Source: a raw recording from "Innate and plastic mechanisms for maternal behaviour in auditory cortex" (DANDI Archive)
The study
Mouse pups away from the nest emit ultrasonic distress calls, and virgin females can learn to retrieve them while co-housed with a mother and litter. The authors imaged excitatory or inhibitory neurons in the auditory cortex of female mice during tones, pup calls and tempo-morphed calls, to ask how much of the cortex's sensitivity to calls is innate and how experience and oxytocin shape it. 'Prototypical' calls have the most common interval between syllables.

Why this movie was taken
NV47 (C57BL/6) was tested for retrieval every 12 h and imaged at baseline, 24 h before, at, and 24 h after first retrieval; this is the last stage. In vivo two-photon imaging of a calcium indicator (type not recorded) in inhibitory neurons; a cell brightens as calcium rises with firing. Prototypical calls were played (session name lists 71b, j6a, 61f), but sound times are not stored. One grey panel, 232 frames, 0.256 s apart, 0-59.14 s, excerpted from raw frames 725-958 of 1220. Running mean of 3 frames (0.8 s), slight smoothing, fixed contrast, enlarged 1.5-fold; no motion or bleaching correction. Scale not recorded; the picture may be rotated or mirrored. The excerpt was not chosen for its content and may be uneventful.

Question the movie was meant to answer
Do inhibitory neurons in the field change brightness while prototypical calls are played, and if so which cells, when and how often?

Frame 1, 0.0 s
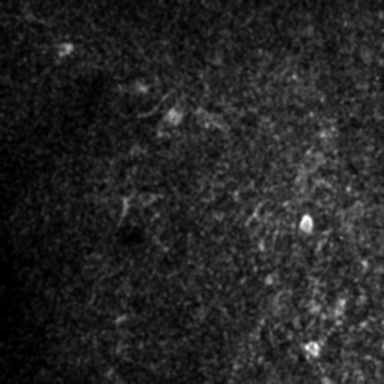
Inhibitory interneurons of the auditory cortex carry the calcium indicator here, so the field is a sparse set of cell bodies set among their own dendrites and axons, while the more numerous excitatory neurons stay dark between them. In the cortex generally, sound drives thalamic and local excitatory input onto such interneurons; spikes open voltage-gated calcium channels, and the released GABA shapes the timing and gain of nearby pyramidal cells. Work on maternal cortex suggests that experience and oxytocin alter this inhibition. This female began retrieving pups about a day ago, and the session asks which interneurons respond to prototypical calls, and how reliably.

At the start, one compact, smooth-edged soma is far brighter than its neighbours, and a second has a bright rim around a dimmer centre, as expected when indicator fills cytoplasm but is largely kept out of the nucleus. A few fainter somata and short neurite segments lie on the opposite side, where the tissue is dimmer overall, perhaps from uneven expression or optical access. Dark patches there are possibly blood vessels. A single frame cannot separate firing from high resting calcium, strong expression or an unhealthy, indicator-filled cell, so this is only the baseline for judging later changes.

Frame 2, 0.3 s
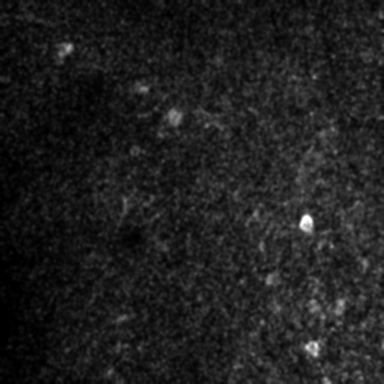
No interneuron gives a clear call-like response in this first quarter second, although the brightest one gains slightly. The somata hold their positions, while the mesh of dendrites and axons between them dims by about a fifth and the lowest, rimmed soma by about a tenth. The curved process beside the mid-field soma and the thin branch farther along fade most.

Two explanations fit the fading neurites. Their calcium may be falling after shared activity just before the excerpt began. More probably, the brain shifted slightly in depth with breathing or movement: a process a micron or so thick leaves the focal plane easily, whereas a soma is thick enough to stay in it.

The brightest soma goes the other way, brightening by nearly a fifth as its surroundings dim, and its dimmer centre becomes less distinct. That could be a small calcium rise or a slice through a different level of the cell, and one step, with frames averaged over 0.8 s, cannot tell them apart. A real transient should keep rising in that cell and then decay while its neighbours stay steady.

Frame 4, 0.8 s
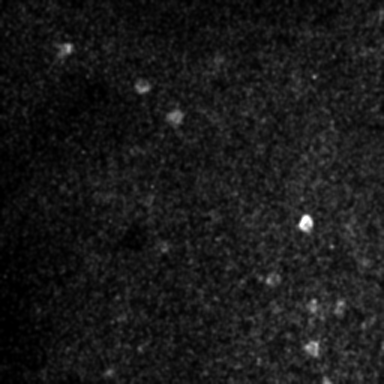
The tissue is most likely shifting in depth while two interneurons gain calcium. The shift shows in the thin neurites and a faint soma below the mid-field cell, which nearly vanish, in the neuropil, which loses more than a third of its signal since the start, and in the rimmed soma low in the field, which dims and loses its dark centre as if the plane were leaving its nucleus.

Against that trend, the brightest soma is about a quarter brighter than at the start, with more of it at the top of the display range, which supports the earlier hint of a calcium rise there. The upper soma beside the mid-field cell gains nearly half and goes from a partial cap to a ring around a dim nucleus. A slice closer to its middle could explain that cell alone, but brightening of both as everything around them dims fits brief firing, perhaps with shared input.

The diffuse neuropil fills every depth, so a shared fall in calcium there, or a loss of collected light, may also contribute to its dimming. Clipping makes the size of the brightest cell's rise a minimum.

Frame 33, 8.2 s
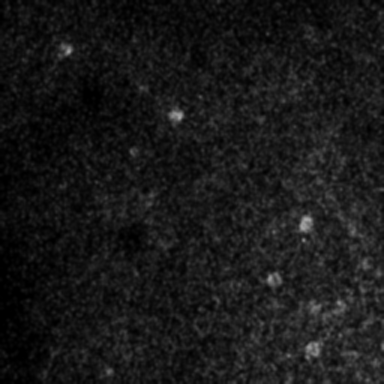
The brightest interneuron probably fires in two brief bouts and then clears its calcium. Its soma loses about 40% of its signal by 2.3 s, brightens again from about 3.1 s, stays high to about 4.1 s, then drops by 4.6-5.4 s and fades slowly to less than half its 0.8 s level by 8.2 s, keeping its size and place. The nearby interneuron below it becomes slightly clearer instead, so a field-wide loss of light cannot explain the fall. The neuropil brightens a little during the rebound, so a small return of the plane may add to it.

The upper soma that had shown a ring follows the same course: it dims by about 2.3 s, partly recovers near 4 s and has mostly disappeared by 8.2 s. A shared time course in two separated cells, without matching changes in the neighbour or the mid-field cell, suggests shared excitatory drive more than re-slicing. A small faint soma emerging below the upper one shows that the tissue still moves.

Without sound times, neither the peaks nor the decline can be tied to a call.

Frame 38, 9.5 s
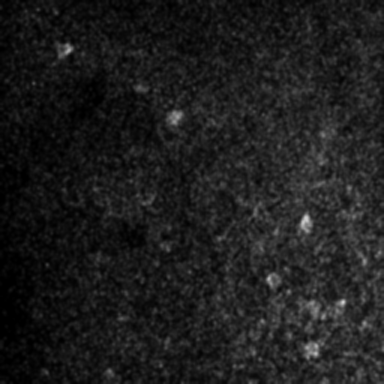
The interneurons probably move through the focal plane again here, and no soma shows a clear call-like calcium rise. Over about a second the brightest soma goes from oval to a teardrop with a pointed upper end, as if the plane now cuts the base of a dendrite, and the far upper soma becomes more triangular. The small faint soma below the mid-field cell disappears by 9.0 s as a flattened one above it emerges. By 9.5 s fine neurites stand out again and the neuropil brightens, perhaps because the tissue is returning toward its starting depth.

The lowest soma briefly shows a straight, beaded process, clearest at 8.7-9.0 s and nearly gone by 9.5 s. Interneuron dendrites are often beaded, so this may be one passing through focus. Local dendritic calcium is possible, but the soma shows no sustained rise.

The brightest cell is reshaped while its overall signal stays nearly level. Re-slicing of this size therefore changes its brightness little, and calcium clearance remains the better explanation of its earlier fade.

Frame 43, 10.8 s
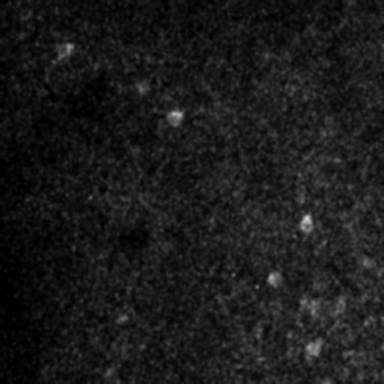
The interneurons are most likely still shifting through the focal plane, and no soma shows a calcium rise that stands apart from this movement. The brightest cell keeps its pointed dendritic end and a steady overall signal but gains a dim centre by 10.2-10.8 s, probably because the plane now enters its nucleus. Its neighbour below does the reverse: a clear rim at 10.0 s becomes a filled disc, brighter on one side, by 10.8 s. Firing should raise calcium across a soma's cytoplasm, so these opposite changes in internal pattern fit re-slicing better than a shared response.

Neurites come and go on the same timescale. A short process beside the mid-field soma and an oblique one near the lowest soma appear at about 10.0 s and are largely gone by 10.8 s, while a small soma in the dimmer tissue emerges. The neuropil is brightest at about 10.0 s and loses about a quarter by 10.8 s, in step with the neurites. Its fine pattern at that peak resembles the first frames more than the frames between, so the tissue probably did return close to its starting depth, for only a second or two.

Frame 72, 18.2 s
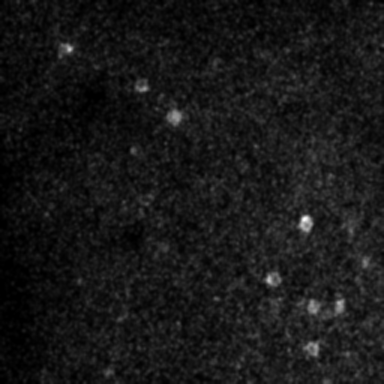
The brightest interneuron shows a brief calcium rise. Its whole cytoplasmic rim brightens around a dim nucleus, gaining about two thirds by 12.0-12.5 s, and most of that gain is gone by 13.8 s, while the neighbour below stays level or dims slightly. The upper soma beside the mid-field cell gains in the same proportion and fades with it. Short bursts of spikes followed by calcium clearance would fit, perhaps with input shared by the two cells. The brightest cell also becomes more oval, so a better-centred slice could contribute, and one event without sound times cannot be called a call response.

By 18.2 s the brightest cell and the upper soma are rising together again, the upper soma with a ring, and the two small somata near the lowest cell become clearer with them. The neuropil does not rise. The plane may have moved closer to these cells' middles, but input shared by several interneurons is at least as likely.

The neighbour below follows its own slower course, nearly doubling from 12 to 17 s as its dim centre returns, which could be re-slicing or a slow gain in calcium. The mid-field cell shows no sustained rise.

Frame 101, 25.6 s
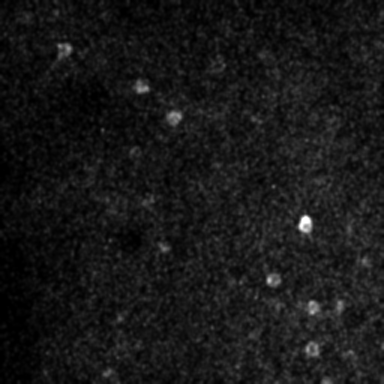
The brightest interneuron probably fires in two strong bouts here, and several other interneurons join the first. Its cytoplasm brightens sharply from 18.4 s and its nuclear area fills in by 20.0-20.7 s. It stays high to about 22.5 s, with a small second peak, then falls quickly by 23.8 s to about its 18.2 s level, with a dim centre, before brightening again by 24.3-24.8 s. The neighbour below shows no matching changes, so a field-wide gain in light cannot explain this. Repeated spiking would fit, whether driven by calls or spontaneous, though clipping hides the true peaks and a brief depth shift may deepen the dip.

The outer small soma rises about two and a half times above its resting level by 20.0 s and fades by 21.2 s. The upper soma beside the mid-field cell roughly doubles by 20.5 s, and a small soma beside the dark, vessel-like patch, faint before, brightens about threefold by 22.3 s. These overlapping rises suggest drive shared by a subset of interneurons.

A small soma below the neighbour appears by 18.4 s, peaks at about 19.0 s and is nearly gone by 20.2 s, probably a brief transient or a pass through focus. The far upper soma's tapering process, gained and lost, shows that movement continues.

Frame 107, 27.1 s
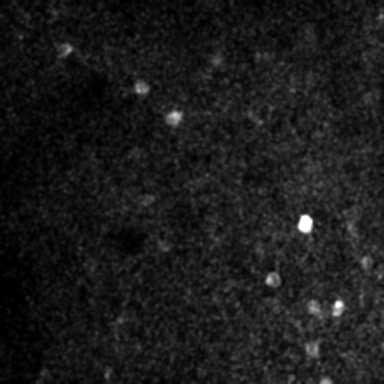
Several interneurons probably begin to fire together here, most clearly the outer of the two small somata above the lowest cell, which had already fired near 20 s. It stays faint until 26.6 s, brightens at 26.9 s and is about two and a half times brighter by 27.1 s, while the small soma beside it holds level. That abrupt, cell-specific rise suits calcium entry during a burst of spikes, although the 0.8 s averaging blurs its true onset.

The brightest interneuron probably receives renewed drive at about the same time: its dim centre shrinks from 26.4 s and is gone by 27.1 s, though clipping hides the size of any rise. A soma cut by the field's edge beyond the lowest cell roughly doubles over the same second, and the one near the side edge gains by more than half. Near-coincidence in these cells favours shared excitatory input, perhaps from a call, but without sound times that remains a guess.

The plane probably shifts too, since the lowest soma loses its clear ring while a faint soma near the field's edge gains one. The neuropil gains about a fifth, so more collected light may add to the smaller rises.

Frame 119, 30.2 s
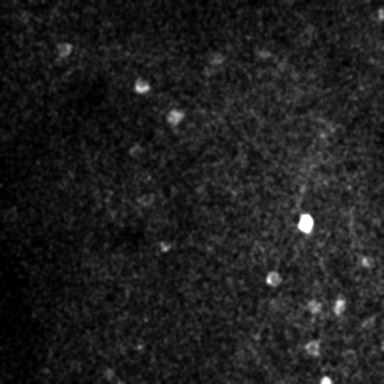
Calcium activity spreads through a subset of interneurons and peaks near the end of this interval. The outer small soma is brightest at 27.6 s, loses more than half of its gain by 28.2 s and partly rebounds to 29.7 s, as a burst followed by a few more spikes would. The edge-cut soma beyond the lowest cell climbs in steps and by 30.2 s is more than twice its 27.1 s level. Another soma cut by the field's edge and the small one beside the vessel-like patch about double, and the upper soma beside the mid-field cell gains about half.

The brightest interneuron apparently keeps its high calcium throughout, filled and clipped, so further bursts would be hidden. At 30.2 s a process appears leading away from its upper end, with brighter neuropil beyond. It may be this cell's dendrite entering focus, or carrying calcium, but one frame cannot decide.

Movement is also evident: the neighbour below loses and regains its ring, and the neuropil gains about a fifth. A gain in light of that size is too small for the doublings, and the mid-field cell ends slightly dimmer. Overlapping rises with different onsets therefore suggest partly shared drive on top of each cell's own firing.

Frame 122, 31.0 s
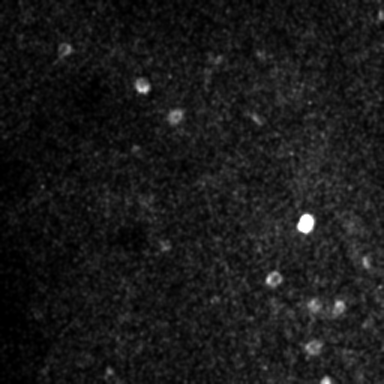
The shared burst of interneuron activity probably begins to subside here. From 30.2 to 31.0 s the edge-cut soma beyond the lowest cell, the other edge-cut soma and the small one beside the vessel-like patch each lose about a third, and the outer small soma about a fifth. The upper soma beside the mid-field cell peaks at about 30.5 s before slipping back. Falling calcium would fit, but the mid-field cell and neuropil also lose about a fifth, so a small depth shift or less collected light contributes.

The brightest interneuron holds its high calcium. Its soma stays filled and clipped and only becomes slightly rounder, so new spikes or early clearance would be hidden. The process leading from its upper end fades by 30.7 s and is almost gone by 31.0 s. Calcium can clear faster in thin dendrites than in somata, but a short oblique neurite appears elsewhere as this one fades, so a pass through focus is the simpler reading and weakens the idea of a dendritic calcium signal.

The neighbour below shows a clearer rim at unchanged brightness and the mid-field cell gains a dim centre, which suits a plane nearer their middles.

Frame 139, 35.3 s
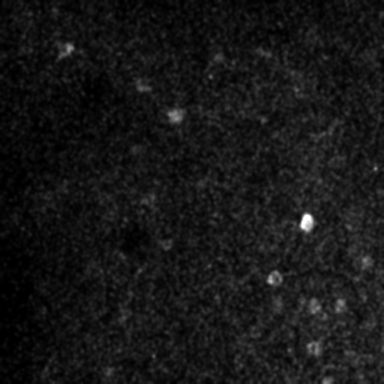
The interneurons that had been active are probably winding down at different times, with calcium cleared faster than new spikes bring it in. The edge-cut soma loses more than half its signal, and the outer small soma fades until, by about 33.5 s, it is level with the small soma beside it. The upper soma beside the mid-field cell loses about half by 32.0 s, rebounds briefly near 32.8 s and is faint by 35.3 s, much as the other active cells fade. The brightest interneuron stays mostly clipped until 34.6 s, but its saturated area is smaller, a tiny dim centre shows at 33.3-33.8 s, and by 35.3 s part of its soma drops below clipping. Firing that tapers off rather than stopping abruptly would fit.

Two cells briefly go against this trend: the soma near the side edge brightens and rounds to a peak at about 31.7 s, and the inner small soma peaks at about 32.5 s before both fade. These could be short transients or re-slicing. No soma starts a new sustained rise.

The neighbour below and the lowest cell also lose about a third, with a clear ring still visible in the neighbour, so a depth shift or loss of light explains part of the decline, though not the larger falls.

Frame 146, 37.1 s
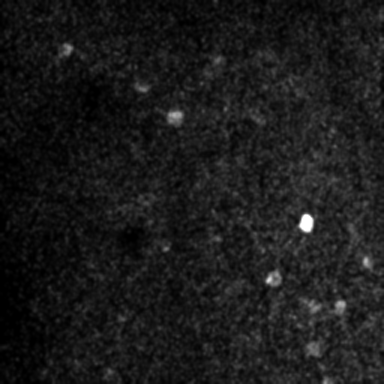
The brightest interneuron probably fires again, interrupting the wind-down described at 35.3 s. Its calcium is lowest at about 35.6-35.8 s, when the dim centre shows clearly, then climbs from 36.1 s until the whole soma is filled and clipped at 37.1 s. A rise within about a second fits a fresh burst of spikes adding to calcium not yet cleared, which suggests repeated bouts rather than one tapering discharge. The outer small soma and the one near the side edge gain about 60% over the same time, so they may share the drive.

Depth movement or more collected light has a part in this. The neighbour below and the mid-field cell gain about a third and the neuropil about a fifth. By 37.1 s the lowest soma has lost its ring and blurred, and the neighbour's dim centre is less distinct, signs of re-slicing. The inner small soma and the lowest soma do not gain in brightness, and the upper soma beside the mid-field cell remains a faint, thin crescent. The rises are thus selective, but with clipping in the brightest cell and a broader gain beneath them, firing is probable rather than shown.

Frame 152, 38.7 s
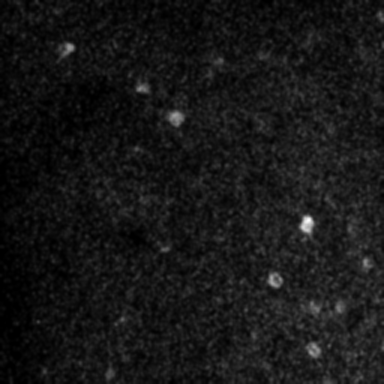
The outer small interneuron probably fires a short burst, overlapping the brightest cell's renewed firing. Its soma, already brighter at 37.1 s, brightens sharply by 37.4 s, stays high to 37.9 s and is faint again by 38.7 s, while the small soma beside it shows no matching rise. The upper soma beside the mid-field cell also gains about half by 37.6-37.9 s before slipping back. As near 20 and 27 s, the outer small soma and the brightest cell are active together, so shared excitatory input regains support; three such pairings without sound times still cannot identify a call.

The brightest cell stays clipped to 37.9 s, then dims, with a less bright patch inside by 38.4 s, probably as calcium is cleared after a bout much shorter than its earlier ones.

Movement contributes: the neighbour and lowest soma regain clear rings, and the far upper soma regains its tapering process. The neuropil also dims, so some of the late fall may not be calcium.

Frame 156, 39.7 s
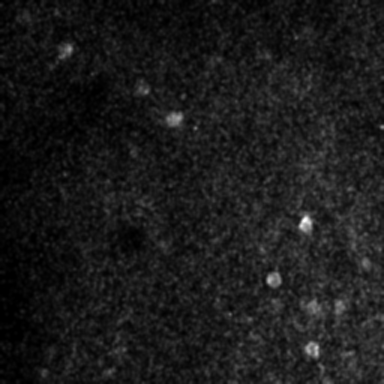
The brightest interneuron probably keeps clearing calcium after its brief bout: its soma dims and a less bright interior shows through to 39.4 s, while the neighbour below keeps a clear ring of similar brightness. The outer small soma stays faint, with no rebound, which supports a short burst that had ended by 38.7 s.

At 39.7 s the brightest cell partly recovers, mainly at its upper, now more pointed end. A few new spikes could do this, but the tissue most likely shifts in depth: the neighbour's dim centre fills in at the same moment, the lowest soma brightens unevenly around its rim, and the neuropil brightens slightly. The far upper soma has also lost its tapering process, and the upper soma beside the mid-field cell goes from a cap to a fainter, fuller outline. With one frame of recovery and several cells re-sliced together, this is not yet a new bout.

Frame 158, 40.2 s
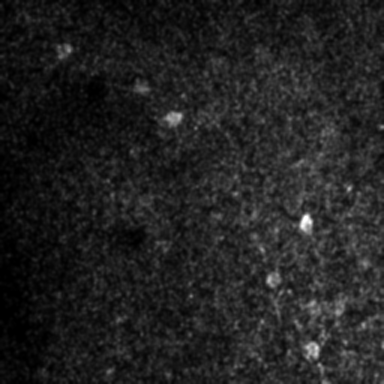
The tissue most likely moves to a depth richer in interneuron neurites, while the brightest interneuron may also be starting to fire again. A thin process appears below its neighbour at 39.9 s and persists to 40.2 s, the neuropil becomes about a third brighter and more textured, and a fine branch shows beside the upper soma next to the mid-field cell. Several somata are re-sliced at the same time: the neighbour dims and turns patchy, the far upper soma fades, and the mid-field cell becomes more angular. Calcium from shared input could brighten neurites, but it would not by itself explain these changes of outline.

The brightest cell keeps gaining over both steps and its upper part fills to clipping as the neighbour dims. This makes a new bout more plausible than at 39.7 s, although its narrower outline means re-slicing could still explain the gain. The outer small soma shows no clear burst alongside it, unlike near 20, 27 and 37 s.

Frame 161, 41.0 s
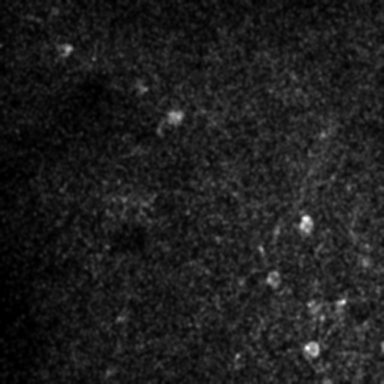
The brightest interneuron does not go on to a full new bout: its clipped area shrinks from 40.5 s, and by 41.0 s a dimmer interior separates a bright upper end from the rest of the soma. The gain that peaked near 40.2 s was therefore either a few spikes whose calcium is now being cleared or, more likely, a pass through a different level of the cell, which makes a new bout less plausible than I suggested.

The tissue is clearly shifting in depth again. The process below the neighbour is gone by 40.7 s, while short neurites sharpen above it and a curved one grows clearer beside the mid-field cell, much as near 10 s, so the plane may be revisiting that depth. The neuropil dims as the lowest soma becomes rounder and brighter.

The outer small interneuron gains a bright spot at its upper edge from 40.7 s. Because the rest of its soma stays faint, a neurite or edge of the cell entering focus fits better than a burst like those near 20, 27 and 37 s.

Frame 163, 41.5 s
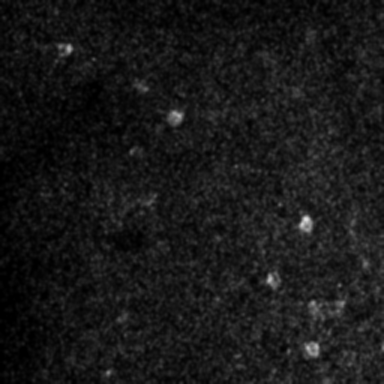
The tissue most likely leaves the neurite-rich depth it passed through at 41.0 s, and no interneuron shows a new calcium rise. The short neurites above the neighbour and the curved one beside the mid-field cell weaken at 41.2 s and are essentially gone by 41.5 s, while the mid-field soma becomes rounder, the far upper soma shows a dim centre and a faint small soma emerges below the mid-field cell. Falling calcium could dim neurites and neuropil, but it would not expose new somatic profiles.

The outer small interneuron loses the bright spot at its upper edge on the same timescale, with no rise in the rest of its soma, which supports a neurite or cell edge passing through focus. The brightest interneuron stays bright at its pointed upper end, with a small dim centre below, so it probably still holds raised calcium without a clear further bout. The neighbour brightens on one side only, which suits re-slicing better than firing.

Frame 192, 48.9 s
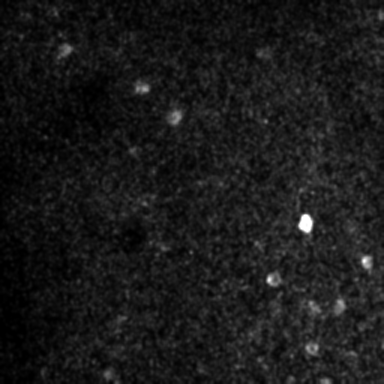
The brightest interneuron probably fires a strong new bout at the end of this interval, after several quieter seconds. It shows one small, brief rise near 44.4 s, when the neighbour below also brightens, and by 47.6 s its soma is a modest ring little brighter than its neighbour's. Its signal then more than doubles within about a second, and by 48.9 s the whole soma is filled and clipped. This low point suggests that it had largely cleared its earlier calcium, so the rise is a fresh burst of spikes.

The soma near the side edge, faint until 47.6 s, becomes more than threefold brighter over the same 1.3 s, probably a second cell firing. The upper soma beside the mid-field cell nearly triples and the outer small soma doubles by 48.6-48.9 s. The neighbour gains only briefly, near 48.4 s, and because the mid-field and lowest cells do not rise and the neuropil barely does, a general gain in light is unlikely. Shared excitatory input to a subset of interneurons, perhaps from a call, is the best guess, though without sound times it stays one.

A thin process above the brightest cell could be its dendrite entering focus, so a depth shift may add a little.

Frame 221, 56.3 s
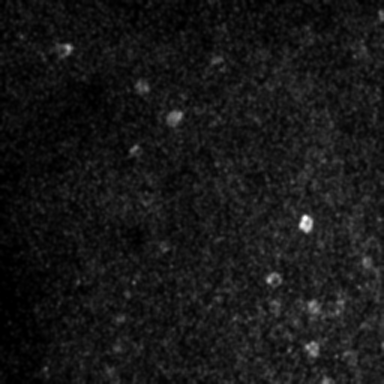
The brightest interneuron probably fires two bouts here, with only partial calcium clearance between them. After its peak near 49 s the soma dims to a smaller profile with a grey centre, holding a level well above rest to 51.7 s, then is filled and clipped again from 52.7 to 55.0 s, and by 56.3 s it is a bright ring around a dim nucleus. The neighbour below keeps a modest ring without matching rises, so a general gain in light cannot explain the second bout, though re-slicing may sharpen the dim centre.

The upper soma beside the mid-field cell follows the same pattern: it dips by about 50-51 s, rises again to about 55 s and fades by 56.3 s. The soma near the side edge loses much of its signal by 50.2 s and is faint by 51.5 s, which supports a brief burst near 48.9 s; in the second bout it gains about half as much. Shared drive thus probably reaches these cells to different degrees, or the brightest cell also fires on its own.

The outer small soma gains only slightly at 55.0 s. Depth shifts continue: by 56.3 s a crescent-shaped soma and the small one below the mid-field cell have come into focus.

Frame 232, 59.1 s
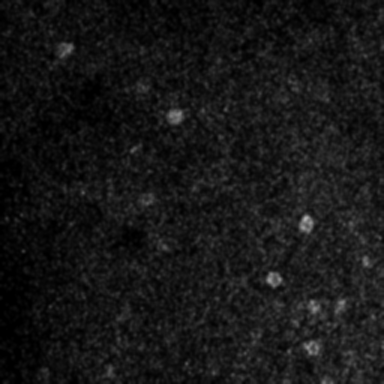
The brightest interneuron probably clears calcium after its second bout, approaching its neighbour's brightness as the excerpt ends. Its ring dims most between 56.3 and 57.3 s and levels off by 57.9 s. A gain of about a third at 58.6 s, when the neighbour also brightens, is gone by 59.1 s, too brief to call another bout. The neighbour keeps its ring and ends slightly brighter, so bleaching or a general loss of light is unlikely to explain the fall. The upper soma beside the mid-field cell fades in parallel and is faint at the end.

Depth movement continues: the crescent-shaped soma disappears by 57.9 s, the small one below the mid-field cell thins to a streak, and a faint ring-shaped soma emerges farther below from about 58.1 s. The outer small soma and the one near the side edge show no new burst.

Across the excerpt, one interneuron fires in repeated bouts, the upper soma rises and falls closely with it, and several others, including the outer, side-edge and edge-cut somata, join some bouts. Shared drive to a subset of interneurons is the best explanation, with movement in depth accounting for the comings and goings of neurites and many changes of outline. Without sound times, none of the bouts can be assigned to calls.

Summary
Inhibitory interneurons turn excitatory input into spikes and GABA release, and the calcium indicator reports their spiking as slow brightening and decay. In this field one interneuron probably fires in repeated bouts. Weaker rises near 0.8, 3-4 and 12 s are followed by strong ones at about 18.5-23 s, 24.3-35 s, 36-38 s, 48-51 s and 52-56 s, with a sharp dip at 23.8 s. It ends as a ring around a dim nucleus, little brighter than its neighbour.

It does not act alone. The upper soma beside the mid-field cell rises and falls with it throughout (correlation 0.84, no lag), and the side-edge, edge-cut, outer small and vessel-side somata share much of its time course (0.59-0.70), whereas cell-free patches do not exceed 0.31. The widest shared activity is near 30 s. The neighbour and mid-field cell follow it only weakly and the lowest cell not at all. Movement in depth re-slices somata and brings neurites into focus, most strongly at 0, 10 and 40-41 s, but in the last two of these the active somata change little.

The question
The movie answers this partly. Some inhibitory neurons do change brightness: the brightest cell in about five strong bouts (dim at 10.8 s, clipped at 31.0 s, dim again at 59.1 s), the upper soma with it, and the outer small soma clearly three times (20.0, 27.6 and 37.6 s) and weakly near 49 s. The edge-cut soma peaks near 30 s and the side-edge soma near 49 s. Bout counts are approximate, because clipping hides peaks and movement in depth mimics small rises.

Whether calls caused any of this cannot be answered, because sound times are missing. Nor can one excerpt show an effect of retrieval experience. In this mouse's recording from 24 h before first retrieval, with different calls, the brightest cell and upper soma already fluctuate together (0.67), so their pairing need not come from retrieving.

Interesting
1. The brightest interneuron holds high calcium for about 11 s (24.3-35 s), with small dips, then recovers a dim nucleus. Prolonged or repeated spiking probably sustains it, perhaps reflecting a particular interneuron subtype or an arousal state; slow calcium clearance alone is unlikely, because the same cell loses much of its signal within a second at 23.8 and 38.5 s. The reversal makes permanent damage less likely. Confidence is moderate. Test it with cell-attached recording, subtype labelling and unclipped imaging.

2. A subset of interneurons fluctuates together while others in the same plane do not. Shared excitatory or neuromodulatory input could explain this. A common depth shift is less likely: somata are thick enough to change little with shifts of a few microns (PMC7318612), and neurites between the cells hardly follow the bouts. The pairing recurs in another recording of this field at the same stage (0.79). Confidence is moderate for shared activity, low for its cause. Test it with trial-aligned correlations, silent periods and body video.

3. The plane seems to revisit a neurite-rich depth (0.0, about 10 and 40-41 s). Brain motion during locomotion or grooming could cause this. In auditory cortex, individual somatostatin interneurons can rise or fall with arousal (PMC10216262), so behavioural state might influence the bouts, but the depth excursions do not coincide with them here. Confidence is moderate for the motion, low for any link. Test it with body video, volumetric imaging and a calcium-insensitive second fluorophore.

